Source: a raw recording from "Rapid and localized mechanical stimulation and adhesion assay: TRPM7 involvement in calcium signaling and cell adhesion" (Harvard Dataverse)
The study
The authors vibrate a soft gel beside human umbilical vein endothelial cells (HUVECs) with a glass probe and measure calcium. One series varies the gel coating; the other compares siRNA against the ion channel TRPM7 with non-targeting siRNA.

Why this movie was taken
It is one of many single-field recordings collected to compare conditions, here TRPM7 siRNA given 2 days earlier (from the file name), on a fibronectin-coated 20 kPa polyacrylamide gel at 37 C. Left: DIC. Right: same field, YPet/ECFP ratio of the Cameleon FRET sensor (higher = more calcium; log scale, blue <=1.5, cyan 2.0, green 2.7, yellow 3.7, red >=5). Brightness follows sensor fluorescence; colour in dim areas is unreliable, and YPet saturation lowers the ratio in the brightest pixels. 40x widefield; pixel size about 0.4 µm (inferred). The 27 frames span 0-696 s unevenly: 30 s apart to 120 s, mostly 10 s apart from 209 to 276 s, then 30 s. One stimulus (about 207 Hz) was logged between frames 5 and 6 (120-209 s), while imaging was paused; the vibration is not filmed, and neither probe position nor target cell is logged. No bleach or drift correction.

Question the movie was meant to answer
Does the calcium ratio change after the vibration in a TRPM7-siRNA-treated cell and, if so, where, how much and for how long?

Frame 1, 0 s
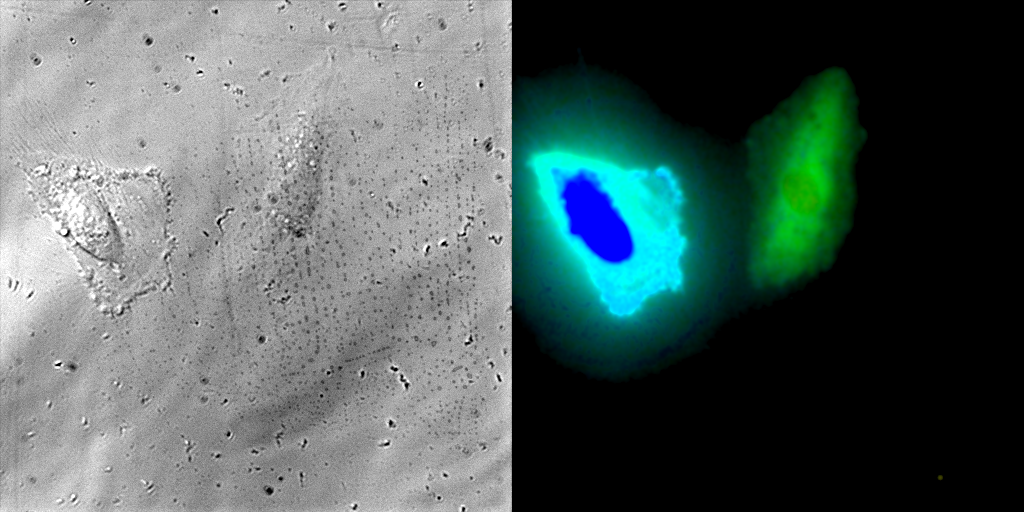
Two endothelial cells, well separated, grip a fibronectin-coated gel through integrins, and their actomyosin pulls against it. Endothelial cells normally hold cytosolic calcium low by pumping it out or into the ER. Stretch can raise it through plasma-membrane channels, with ER release often amplifying the entry. TRPM7, a calcium- and magnesium-permeable channel fused to a kinase, is one candidate for that entry. siRNA given two days ago should have reduced it, though this field cannot show by how much. The vibration will test whether the remaining machinery still responds.

Before the stimulus, both cells are attached and spread. The left cell has a thick, granular centre, a broad thin lamella and a beaded, ruffled margin. Fine parallel lines fan from one edge, probably retraction fibres or gel creased by traction. The right cell is elongated and much flatter, with granules around its centre.

The Cameleon ratio is near 2 in the left cell's lamella and roughly 2.5-3 across the right cell, slightly higher over its nucleus. The left cell expresses far more sensor, so its very low centre is probably YPet saturation rather than low calcium, and the difference between cells need not be calcium. A single frame cannot establish that either is at rest.

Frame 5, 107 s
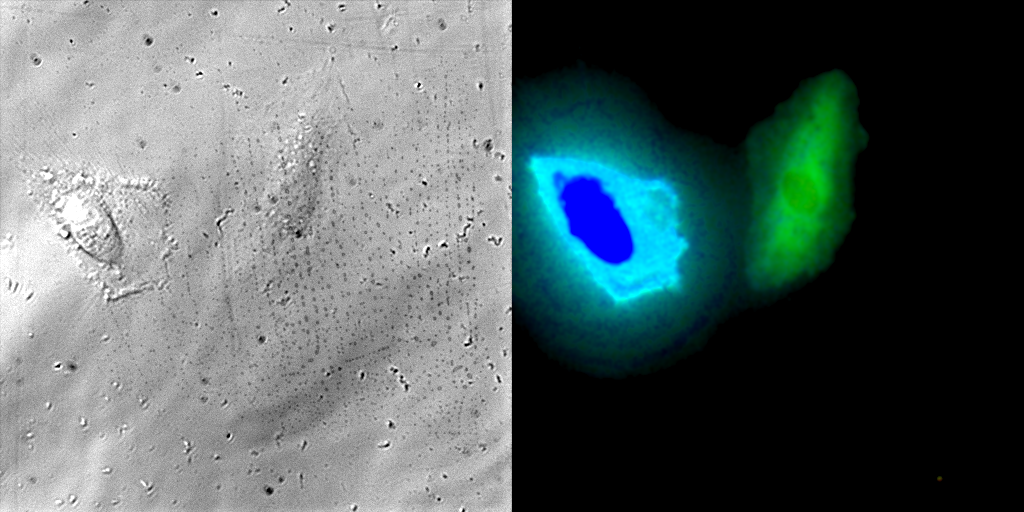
Both endothelial cells stay calcium-quiet before the vibration, with no spike, wave or local flash at 30 s sampling, though briefer events could be missed. The left cell's lamella ratio slides gradually from about 2.0 to 1.95, and the right cell falls by a similar 2-3% throughout, nucleus and cytoplasm alike. Calcium clearance or YPet bleaching could each do this; the out-of-focus glow around the left cell falls too, but it is light from the same sensor and cannot tell them apart. Any response must therefore stand out against a slightly sloping baseline.

The left cell remodels its edge without an accompanying calcium rise. Its rounded, beaded lower tip pulls in steadily by about 5 µm and becomes a smooth-sided point, while the ruffle at its upper free corner subsides. Actomyosin tension is probably drawing the margin taut between remaining adhesions as protrusion weakens there. The shortening appears in both DIC and sensor fluorescence, so the DIC focus shift at 107 s does not explain it. Without a control cell, none of this can be attributed to TRPM7 loss.

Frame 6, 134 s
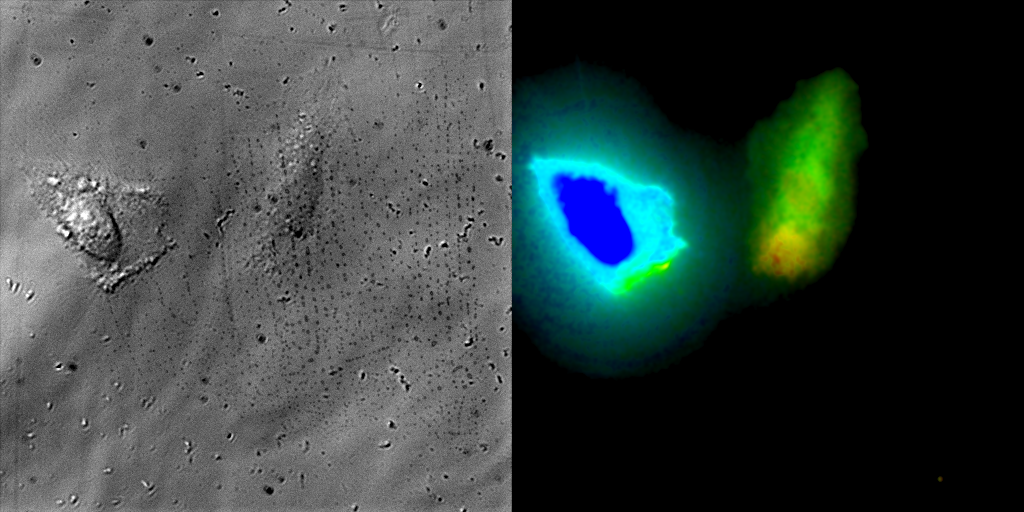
The right cell now carries a cell-wide calcium rise, steepest at one end, in this first frame after the vibration (209 s by the log; the preceding frame is 120 s). The ratio climbs from about 2.5 to nearly 3.8 at its lower end, from 2.7 to 3.2 over the nucleus and from 2.6 to just under 3 in its upper half. Such a gradient against a falling baseline suggests calcium entering or released at the lower end and spreading. That end has also been disturbed: its thin lamella is newly crumpled, its edge has drawn back about 3 µm, and a particle just beyond it is gone. The probe probably acted nearby. Leftover TRPM7, other channels, ER release or a small membrane leak could supply the calcium; onset and peak were missed.

The left cell has pulled its lower free corner in by roughly 10 µm, gathering the margin into a thick fold that faces the same gap between the cells, probably by contraction after adhesions there gave way. The ratio reaches 2.4-2.9 along this fold while the rest of the lamella stays near 2. Local calcium is likely, but movement between YPet and ECFP exposures could mimic it, and the saturated centre cannot report.

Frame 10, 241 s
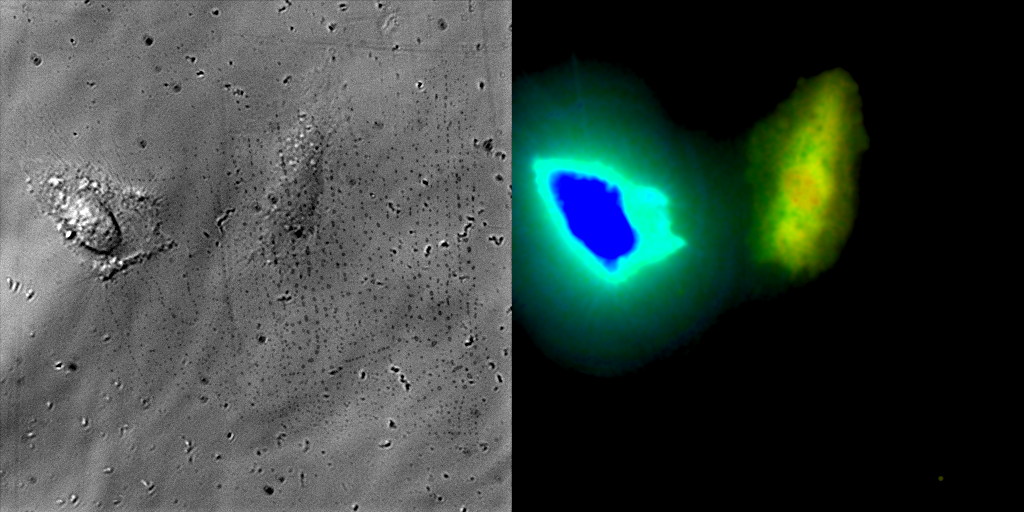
The right endothelial cell evens out its calcium and then keeps gaining. Within 7 s by the log, its lower end falls from nearly 3.8 to about 3.3 while the nucleus climbs to 3.6; the upper half follows more gradually, to about 3.4 by 37 s. Calcium probably spreads by buffered diffusion, perhaps aided by ER release; a fast regenerative wave would usually cross a cell this size within seconds. Because most of the cell stays above its pre-vibration level and is still rising, entry or release probably outpaces the pumps. The siRNA has therefore not abolished a response, though TRPM7's share is unknown. The lower end meanwhile withdraws roughly another 4 µm and its crumpled surface begins to smooth, probably through contraction or lost adhesion at the disturbed edge.

The left cell now joins in modestly. At the first of these frames its lamella ratio grades from about 2.4 at the fold to 2.1 near the body; the gradient then fades, leaving the lamella at 2.1-2.15. This spread inward from the edge is hard to explain by image movement, so the calcium at the fold was probably real. The out-of-focus glow rises too, so the saturated body may share the increase. The lower tip pulls in a few more micrometres.

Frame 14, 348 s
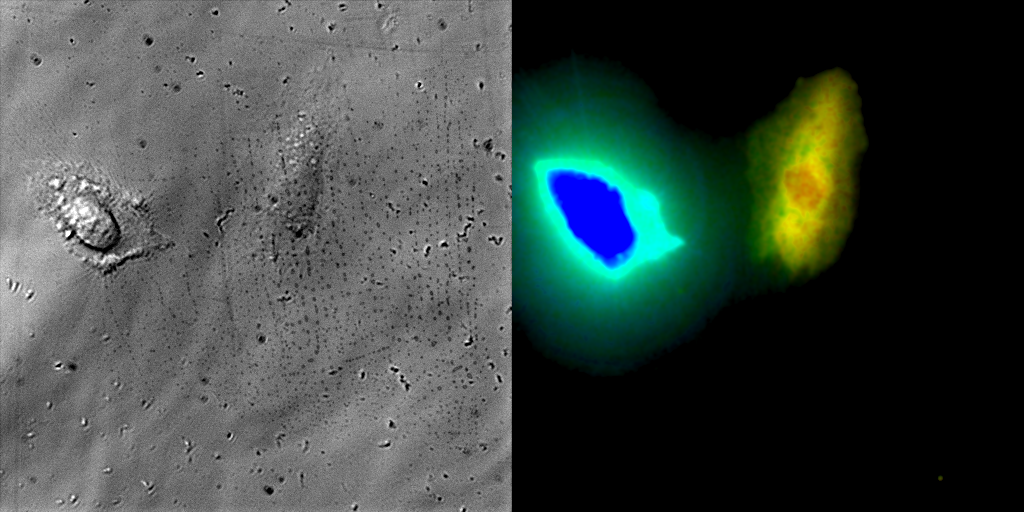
The right endothelial cell keeps raising its calcium, now as a whole. Its upper half and nucleus creep up over the first three frames, and by the last one most of the cytoplasm is near 3.7 and the nucleus about 4. That final step spans about 30 s by the log, so it needs no sudden acceleration. The lower end, which had been falling, climbs again slightly, to about 3.4, so diffusion from that end cannot be the whole story: fresh calcium is outpacing the pumps. Sustained entry, perhaps store-operated after ER release, or a second ER discharge could supply it; in intact arterial endothelium, local entry through TRPV4 leads to just such slow, persistent global rises (PMC6692577). At roughly 100 s or more after the vibration, its link to the stimulus is less certain. The lower end draws back only a micrometre or two more.

The left cell's lamella stays near 2.1, which argues against a field-wide optical cause. Its upper free corner pulls in by a few micrometres over these frames, in fluorescence as well as DIC, so contraction or weakened adhesion continues without a matching calcium rise there.

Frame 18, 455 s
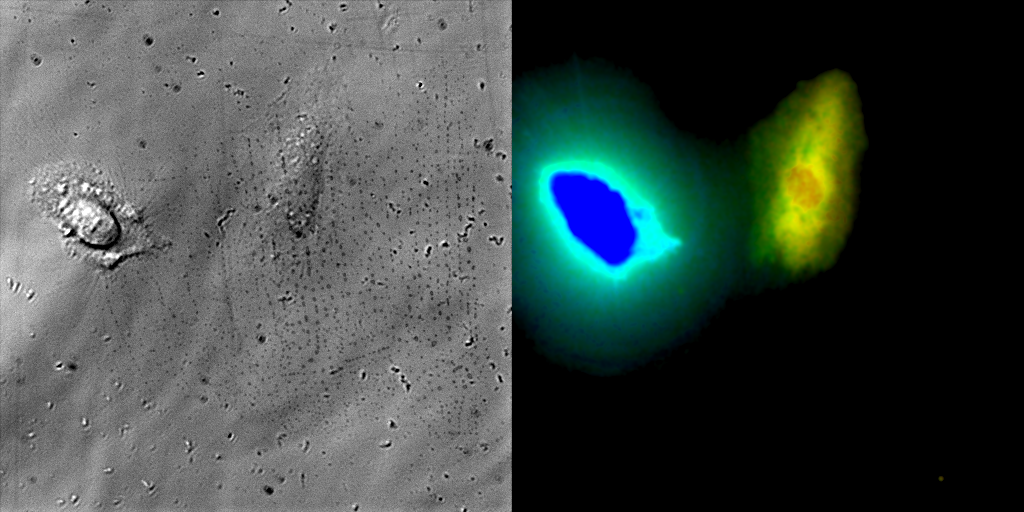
The right endothelial cell passes from building its calcium response to slowly winding it down. The ratio is highest around 375 s, when much of the cell is near 3.7-3.8 and the nucleus about 4, then eases to roughly 3.4-3.6 across the cytoplasm by 455 s, with the nucleus near 3.8. Pumps, probably SERCA and the plasma-membrane Ca²⁺-ATPase, now seem to slightly outpace entry or release, although YPet bleaching could account for part of so gentle a fall. The cell remains well above its pre-vibration ratio at least 3.5 minutes after the vibration by the log, so some calcium supply probably persists, store-operated entry being one candidate. There is no second spike or wave.

The left cell's lamella slips only slightly, to just under 2.1, while its upper free corner withdraws a few micrometres more and rounds off, consistent with continuing contraction or adhesion loss. Its lower tip holds. A small low-ratio patch beside the body is probably YPet saturation as the lamella thickens there, rather than local calcium removal.

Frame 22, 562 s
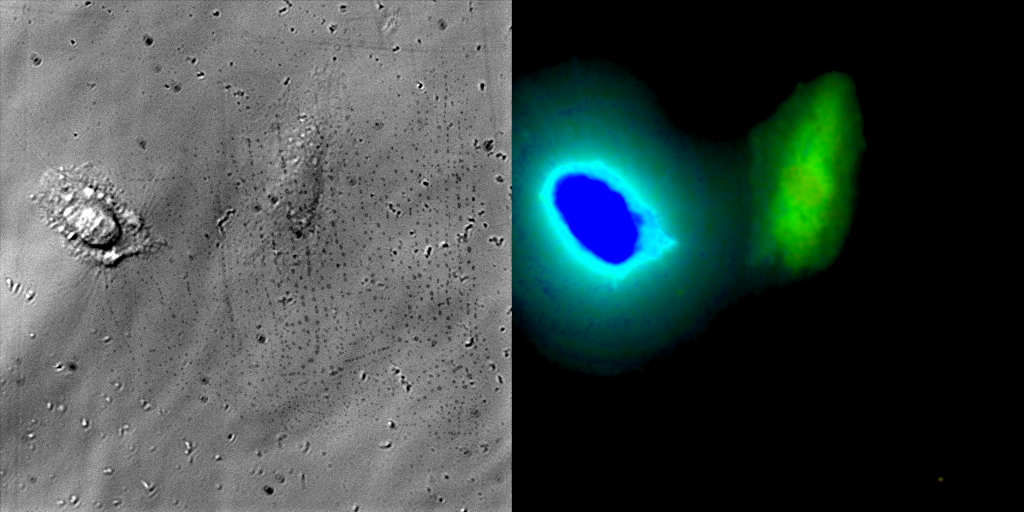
The right endothelial cell is now clearing its calcium load, and the whole cell recovers together. The fall begins gently and quickens after 482 s: the cytoplasm drops from about 3.4 to 2.8 and the nucleus from about 3.7 to 3.0, keeping its small lead over the cytoplasm. Supply has probably weakened, perhaps as entry channels close or ER release ends, letting SERCA and plasma-membrane pumps win. YPet bleaching may contribute, but the left cell's much smaller fall, from roughly 2.1 to 2.0 in its lamella, argues against a shared optical cause. The right cell approaches its pre-vibration ratio; a drifting baseline prevents calling this full recovery.

By the log this is at least 5.5 minutes after the vibration. The response is thus slow and transient despite the siRNA. The cell's withdrawn lower end does not spread back as calcium falls.

The left cell's free tip shortens by only a couple of micrometres, so its retraction has nearly stalled.

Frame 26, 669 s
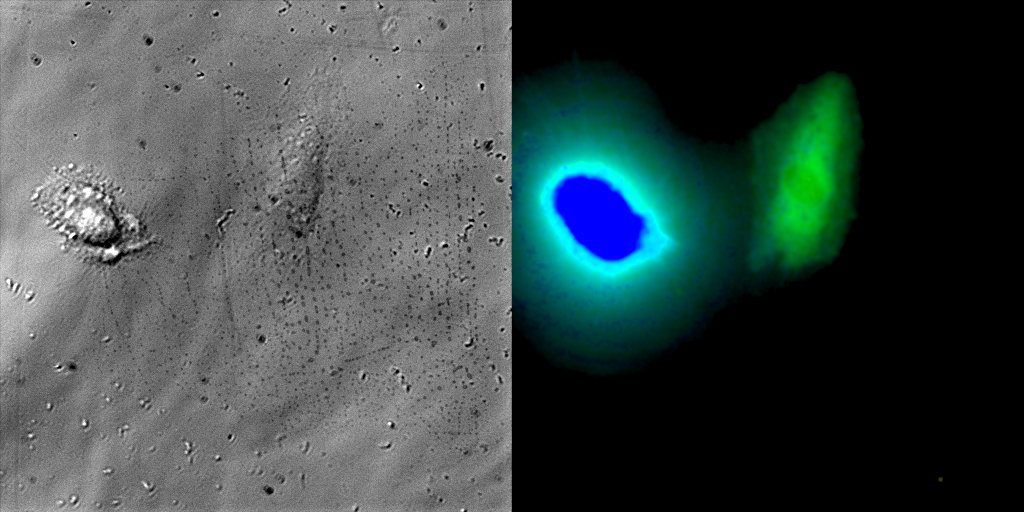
The right endothelial cell finishes clearing its calcium and settles at a new steady level. Most of the remaining fall comes by 589 s: the cytoplasm drops from about 2.8 to 2.6 and the nucleus from 3.0 to just above 2.7, after which both change little. This levelling suggests that SERCA and plasma-membrane pumps again balance the leak. The cell is now at or slightly below its pre-vibration ratio, but YPet bleaching could have lowered the baseline, so calcium itself need not be fully restored. The nucleus again reads only a few per cent above the cytoplasm, much as before the vibration, as expected when calcium falls in both compartments, which exchange it freely through nuclear pores.

The left cell's lamella stays near 2.0 and its free tip creeps back by only a micrometre or two, so retraction has almost stopped. Its saturated body reaches about 2 µm farther toward that tip, probably because cytoplasm thickens there. Its changed granular look in DIC is mostly focus.

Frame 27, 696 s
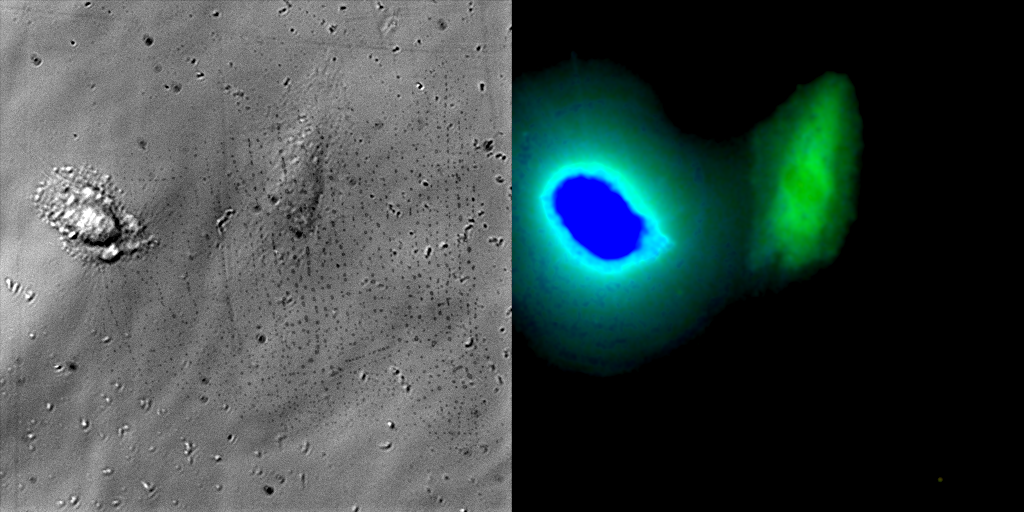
Both endothelial cells hold steady, so calcium entry and removal appear balanced again. The right cell's cytoplasm stays near 2.5-2.6 and its nucleus near 2.7, with no renewed rise. In the left cell, the free tip and overall outline hold. The ratio edges up on one side of its rim and down on the other, which fits a slight YPet/ECFP misalignment better than a calcium signal.

In answer to the movie's question, the right cell did respond after the vibration, despite the siRNA. Its rise was first seen strongest at the lower end, which was crumpled and withdrawing in the same frame; it evened out, peaked roughly 2-3.5 minutes after the stimulus by the log, and had largely subsided by about 6-8 minutes. Slow entry or ER release later overtaken by pumps fits this course. The left cell's rise was much smaller but began at an edge facing the same gap and spread inward, so it was probably real. Disturbance of both facing edges makes the vibration a likely cause, but neither that nor TRPM7's share can be settled without the unfilmed onset, a knockdown measurement and control-siRNA cells.

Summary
Endothelial cells hold cytosolic calcium low by pumping it into the ER or out of the cell. Opened membrane channels or ER release can overcome those pumps until clearance catches up.

Times below are frame labels, with logged times in parentheses. Up to 107 s (120 s), neither cell produced a calcium transient. At 134 s (209 s), in the first frame after the vibration, the right cell's lower end stood near 3.8, its nucleus at 3.2 and its upper half just under 3. The same lower end was newly crumpled and drew back 6-8 µm in all, mostly by 241 s (246 s). Its calcium excess eased within seconds as the rest of the cell rose, then the whole cell climbed together and peaked near 3.7-3.8 at about 375 s (336 s). The fall was gentle at first, fastest from 482 to 589 s (456-576 s), then levelled near 2.6. Slow entry or ER release, later overtaken by pumps, fits this course.

The left cell's calcium rose first along a newly folded edge facing the same gap (2.4-2.9), then spread inward, lifting the lamella from about 1.95 to 2.15 before it eased to 2.0. The cell withdrew much of its lamella, starting before the vibration, and compacted around its thick body.

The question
The movie answers partly. After the vibration, the right cell's ratio rose from about 2.5 to 3.8 at its lower end (134 s frame), then across the cell to about 3.7-3.8, with the nucleus about 4 (348-375 s frames). It peaked roughly 2-3.5 minutes after the stimulus and largely subsided by 6-8 minutes (562 and 589 s frames). The left cell's rise was about 10% in its lamella and probably real, but its body is saturated and its edge was moving.

Crumpling of the right cell's lower end and folding of the left cell's facing edge suggest the probe acted between them. A control-siRNA recording from the same dataset (2011-01-06, cell 10) shows a similarly crumpled edge with a local calcium rise that fades within about 20 s. A same-day control cell (dish 1, cell 9) shows no prompt response, only a rise of about 5% more than a minute later. This right cell's slow climb is thus unusual, but two controls cannot show whether the siRNA matters. The unfilmed gap hides the onset and any earlier peak, a spontaneous event cannot be excluded, and knockdown was not measured, so TRPM7's contribution stays unknown.

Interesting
1. The left cell retracts for minutes, beginning before the vibration and without a calcium rise at that stage. Adhesions may be failing under actomyosin tension. TRPM7 takes part in regulating contractility and adhesion in other cells (PMC8429465), but TRPM7-silenced HUVECs kept normal actin organisation (PMC10052067), and phototoxicity or heavy sensor expression could also explain this. The retraction is clear and its cause a guess. Unstimulated control-siRNA cells, dim expressers and blebbistatin would help.

2. The right cell's rise is strongest first at its disturbed end, then that end falls and climbs again with the whole cell. Local entry, or a small membrane leak, followed by store-operated entry is possible. I am confident of the sequence after 134 s but not of the mechanism. Filming through the stimulus, with calcium-free medium, thapsigargin, an Orai blocker or a membrane-impermeant dye, would separate the sources.

3. The right cell's nucleus reads a few per cent above its cytoplasm before the vibration, at the peak and after recovery; only in the first seconds after imaging resumes does it lead by more, as calcium arrives from the lower end. A lead this constant suggests sensor environment or thickness more than a distinct nuclear signal. Compartment-targeted sensors, calibrated with ionomycin and EGTA under confocal imaging, could tell.

